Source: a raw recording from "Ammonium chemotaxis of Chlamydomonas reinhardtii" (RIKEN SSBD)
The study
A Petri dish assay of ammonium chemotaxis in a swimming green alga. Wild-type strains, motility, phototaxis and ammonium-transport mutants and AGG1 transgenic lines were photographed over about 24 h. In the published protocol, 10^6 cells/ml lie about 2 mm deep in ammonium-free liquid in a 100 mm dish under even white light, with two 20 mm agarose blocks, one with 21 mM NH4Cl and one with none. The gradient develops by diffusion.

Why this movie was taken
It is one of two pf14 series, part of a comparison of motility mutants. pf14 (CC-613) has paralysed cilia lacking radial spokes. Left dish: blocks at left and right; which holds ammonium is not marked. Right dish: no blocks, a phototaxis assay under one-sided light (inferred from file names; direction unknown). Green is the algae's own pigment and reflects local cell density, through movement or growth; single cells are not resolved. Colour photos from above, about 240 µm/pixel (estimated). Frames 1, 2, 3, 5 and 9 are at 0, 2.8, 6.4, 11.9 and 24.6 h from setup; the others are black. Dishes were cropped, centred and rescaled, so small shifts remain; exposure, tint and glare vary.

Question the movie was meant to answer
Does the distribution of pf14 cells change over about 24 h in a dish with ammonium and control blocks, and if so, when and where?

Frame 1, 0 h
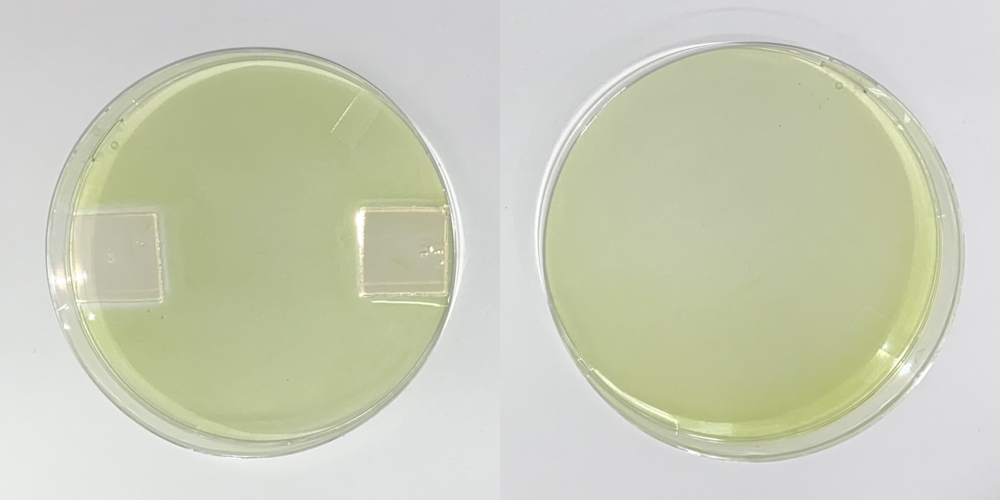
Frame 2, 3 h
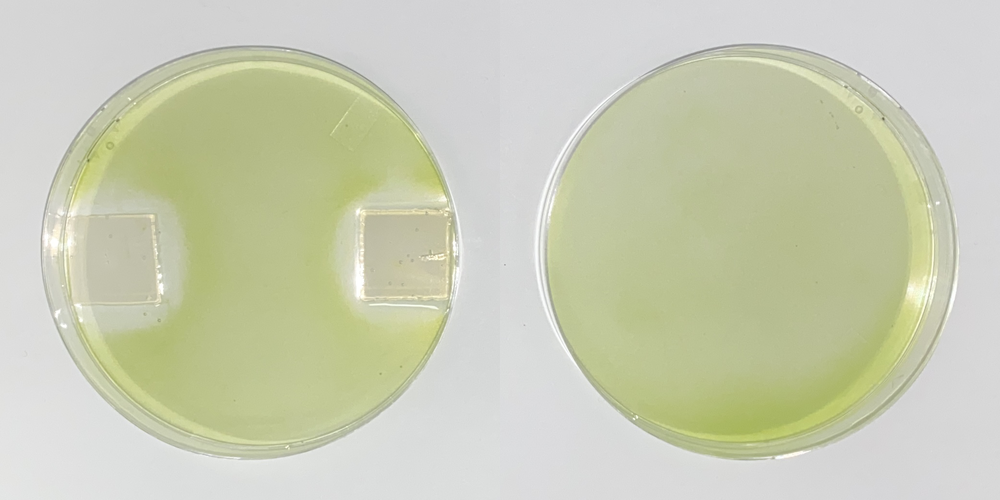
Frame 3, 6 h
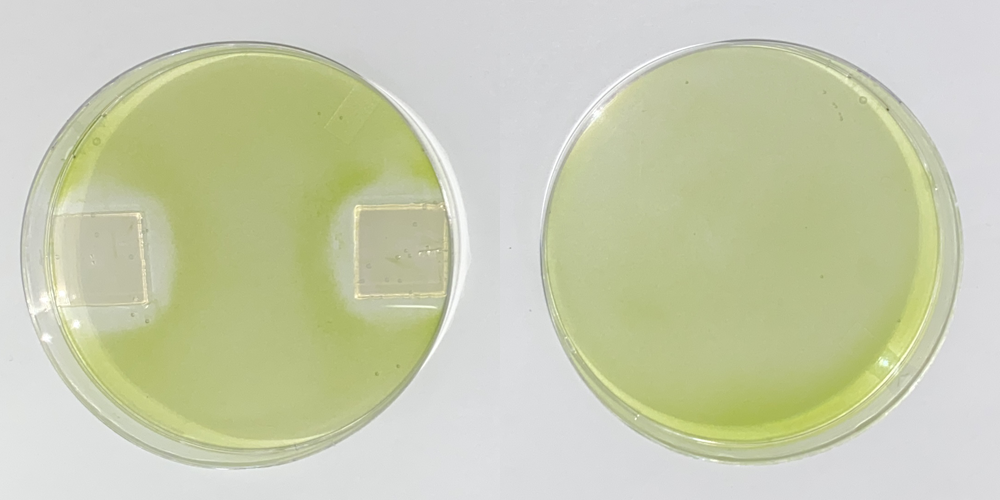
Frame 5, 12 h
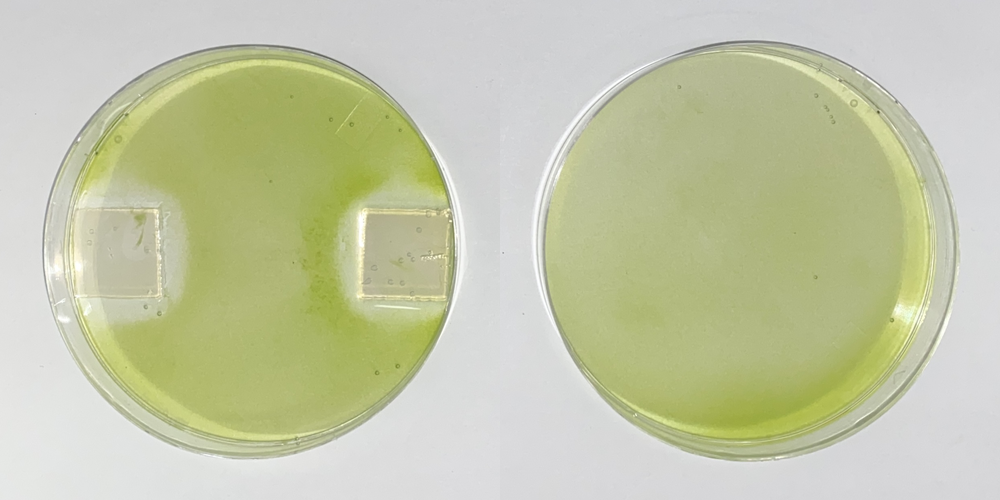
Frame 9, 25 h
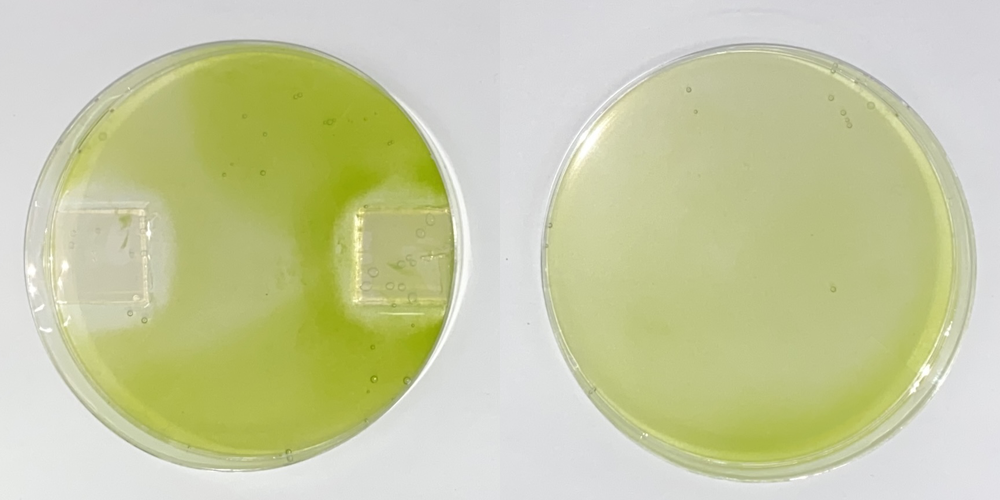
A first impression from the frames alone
The layer near the right block gains pigment without measured loss on the left. The right rim deepens from 6 h and the whole right side is much greener at 25 h, while the notes' measurements put the left-to-centre layer within about 5% of its 12 h value and the block-free dish does not rise. Gain without drainage points to growth or chlorophyll recovery fed by the right block rather than cells crossing the dish. This matters because the end picture resembles attraction, so end-point photographs could mistake nitrogen feeding for chemotaxis in any strain. The source is unmarked.

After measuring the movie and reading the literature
Non-swimming algae turn greener near one block
In five of five dishes of algae that cannot swim, the side near one block became much greener between about 11 and 25 hours while the far side did not lose nearly enough green to have supplied it, which fits local feeding and growth, although cells were not counted and the ammonium block is unmarked.

First, what is missing: no cells were counted, no barrier or swapped-block dish exists, no swimming strain was available as a positive control, and the ammonium block is unmarked. The cause is therefore inferred; only the distribution of green is seen.

pf14 cells have paralysed cilia and should not gather by swimming, yet by 25 h the right of the dish is strikingly greener. The strip facing the right block overtakes the left one by 6.4 h and is 2.2 times as dense in blue by 24.6 h. Between 12 and 25 h upper-left and left-front green stays put in blue, while centre and lower left rise 10% and 28%. The first reader's 'within about 5%' is thus only locally right.

If the far left had supplied the gain, it should have lost 0.31 to 0.76 blue units in the last interval. It lost none in 5 of 5 dishes (two pf14, three pf18), and in two dishes the required loss exceeds all the green there.

Several measurements cut the other way. In main, uncorrected red loss is a quarter of the gain, and far-left red falls by 0.010, close to a quarter transfer; it becomes a gain only after correction from the block-free dish. Over the first 12 h corrected red gain and loss are nearly equal (0.017, 0.013). One uneven, near-saturated pf18 dish loses a little blue far left in mid-course, and the other two pf18 dishes dip slightly after correction. Greening on the left could also hide a loss. I therefore exclude the far side as the main source of the late gain, not as a minor one, and make no claim for the early period.

Could the images create this? Both sides share one photo, so exposure cannot make one side rise alone, but the phone's blue response exaggerates it: red rises 22% where blue rises 82%. Photos are single time points, from above; depth is projected, which cannot separate settled from suspended cells. Cropping and masking leave rims and blocks out; including them keeps gain far above loss in main.

The likeliest explanation, about 80%, is growth and re-greening of stationary cells. The source paper reports a 14.3 h doubling time with ammonium, and starved Chlamydomonas regain chlorophyll within 24 h of resupply. The block-free dish is a weak control, being a phototaxis dish under one-sided light.

The finding is largely anticipated. PMC10319813 plots the pf14 index, which did not exceed 2.00, and sets that threshold regardless of duplication time. What remains is the budget. By my approximate index 2 of 5 dishes, both pf18, exceed 2.00; with regions unlike the authors', I claim no contradiction.

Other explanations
1. Cells crossing the dish (swimming, gliding or revertants): about 4% as the main cause; a minor contribution up to roughly a quarter of the gain is not excluded in main by uncorrected red. As the main source it needs far-left blue losses of 0.31-0.76; none occurred in 5 of 5 dishes. Hidden loss under simultaneous left greening is untested.
2. Short-range passive movement (settling, flow at block placement, clearing near blocks): very likely shapes the picture, about 8% as the main cause of the late gain. For: by 2.8 h haloes with darker margins surround both blocks; pf18 11_23 is swirled at 0 h; material just outside my mask is not fully budgeted. Against: it should conserve pigment, and including rim and blocks leaves gain far above loss in main (blue 0.280/0.006).
3. Optical change (exposure, tint, tone curve, clumps dispersing): about 8% as the main cause; it affects size. Against: both sides share one photo, and the right side rises in all three channels.
4. Greener cells without division: a version of the best explanation, cannot be separated here.

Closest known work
PMC10319813 (opened, read in part) is nearest: same assay and strains, apparently the same experiments; reports the pf14 rise below 2.00, a threshold set regardless of duplication, and the 14.3 h doubling time. Left as new: only the budget showing no matching far-side loss, in five dishes.
PMC11621555 (opened, passages): pf18 responds significantly less than wild type in lanes; wild type accumulates at the source and decreases at the sink. Same: non-swimming control and sink loss as a sign of migration. Differs: index normalised to the lane mean; no growth budget in the passages read.
PMC4320484 (opened, passages): N resupply restores chlorophyll within 24 h and raises fresh weight in starved Chlamydomonas. Same: plausible mechanism. Differs: mixed culture, longer starvation, no gradient.

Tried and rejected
Front position and edge width: unstable early and in uneven dishes, no claim. Cell number from OD: blue and red disagree in size and no calibration was available. First planted test used a donor area that itself includes greening regions, so its '+0.197 observed' overstated the case; replaced by the far-left test. My earlier statement that all channels show almost no loss was too strong for uncorrected red in main. Literature searches for growth mimicking chemotaxis in algae found nothing closer. A check was a syntax error. A check's output was truncated and completed in a check.

